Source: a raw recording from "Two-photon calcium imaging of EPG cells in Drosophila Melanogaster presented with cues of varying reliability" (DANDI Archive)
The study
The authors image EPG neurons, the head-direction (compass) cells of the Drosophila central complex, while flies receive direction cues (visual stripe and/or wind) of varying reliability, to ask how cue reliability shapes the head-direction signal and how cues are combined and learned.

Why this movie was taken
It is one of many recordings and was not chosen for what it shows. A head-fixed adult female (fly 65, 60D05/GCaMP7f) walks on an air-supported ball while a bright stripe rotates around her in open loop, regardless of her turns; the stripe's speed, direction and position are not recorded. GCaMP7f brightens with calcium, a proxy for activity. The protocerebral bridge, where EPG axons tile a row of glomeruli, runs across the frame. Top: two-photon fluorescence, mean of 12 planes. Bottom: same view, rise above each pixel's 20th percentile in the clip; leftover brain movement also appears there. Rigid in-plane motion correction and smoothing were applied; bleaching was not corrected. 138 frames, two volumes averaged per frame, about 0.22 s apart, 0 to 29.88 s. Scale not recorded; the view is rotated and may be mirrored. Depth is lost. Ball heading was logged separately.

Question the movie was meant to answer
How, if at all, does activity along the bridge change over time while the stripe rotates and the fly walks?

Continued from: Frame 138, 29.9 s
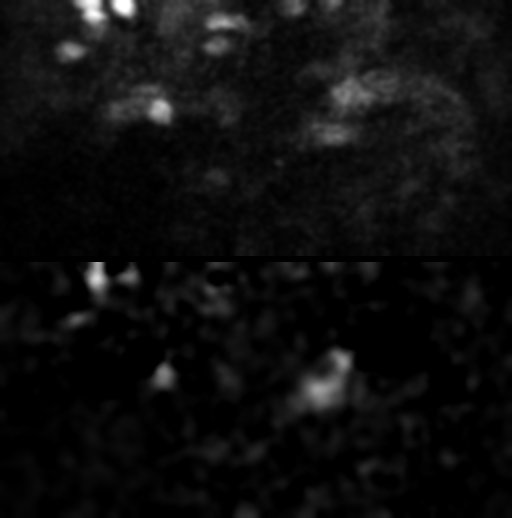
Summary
EPG neurons hold the fly's heading estimate as one activity bump on the ellipsoid body ring. From other work, recurrent excitation and broad inhibition sustain it, while visual and self-motion inputs move it. Their axons repeat it as a peak in each half of the bridge. At 0 to 0.2 s, tissue displacement dominated the signal. From 0.4 to 10.7 s, calcium centred on the innermost glomeruli of the arched half, with brief outward excursions about every 2 s. At 10.9 s activity moved within two frames to the outer arch, with a partner peak in the other half. Both peaks shifted the same way by 14.4 s and stayed strong, though pulsing, until 17.2 s. After 19.4 s the bump again swung between inner and outer glomeruli until 29.9 s, when it lay on the inner ones. Peak strength dipped several times, probably through real weakening or movement in some cases and depth shifts in others.

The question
Activity along the bridge does change, in two ways. The slow change is from inner glomeruli to the outer arch and partly back. On top of it runs a beat of about 1.9 s (0.52 Hz): the inner glomeruli brighten while the outer arch and the other half dim, then the reverse. The beat is about five times the level of neighbouring rhythms in these terminals and missing from the cell bodies, so displacement does not explain it. It recurs in a second recording of this fly and in one other fly, while two further flies cycle at half that rate (3.9 s), all with different walking. The common driver is therefore probably the stripe, pulling the bump only partly. The bump did not simply copy her turning: it stayed on the inner glomeruli while she turned 120 degrees (4 to 10 s), and moved at 10.9 s with no net turn logged. The 1 s ball log cannot exclude a fast turning rhythm, and the movie does not resolve whether each cycle is a swing or a full circuit.

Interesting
1. The compass beats with a period shared across flies, yet this fly's bump spends seconds on one side. Self-motion input or a learned preference may compete with a stripe moving too fast to capture it. Confidence is moderate for the beat and low for the cause. The stripe record, a slower stripe and darkness trials would test it.

2. The move at 10.9 s lit the outer limb before the crown and skipped the arch's inner end. The bump may have jumped, or crossed the join where a half's two ends represent neighbouring headings. Confidence is low to moderate. Imaging the ellipsoid body, where no join exists, would separate these.

3. The partner peak was clear when the arch's peak lay outward and its midline-side terminals changed most, by over half of baseline. With inner peaks, the other half's outer end rose by about a third early on but slowly, without the beat, and did not return at the end. Uneven depth coverage is likeliest. Confidence is low. Normalising each glomerulus in individual planes, with a calcium-insensitive red marker, would test it.

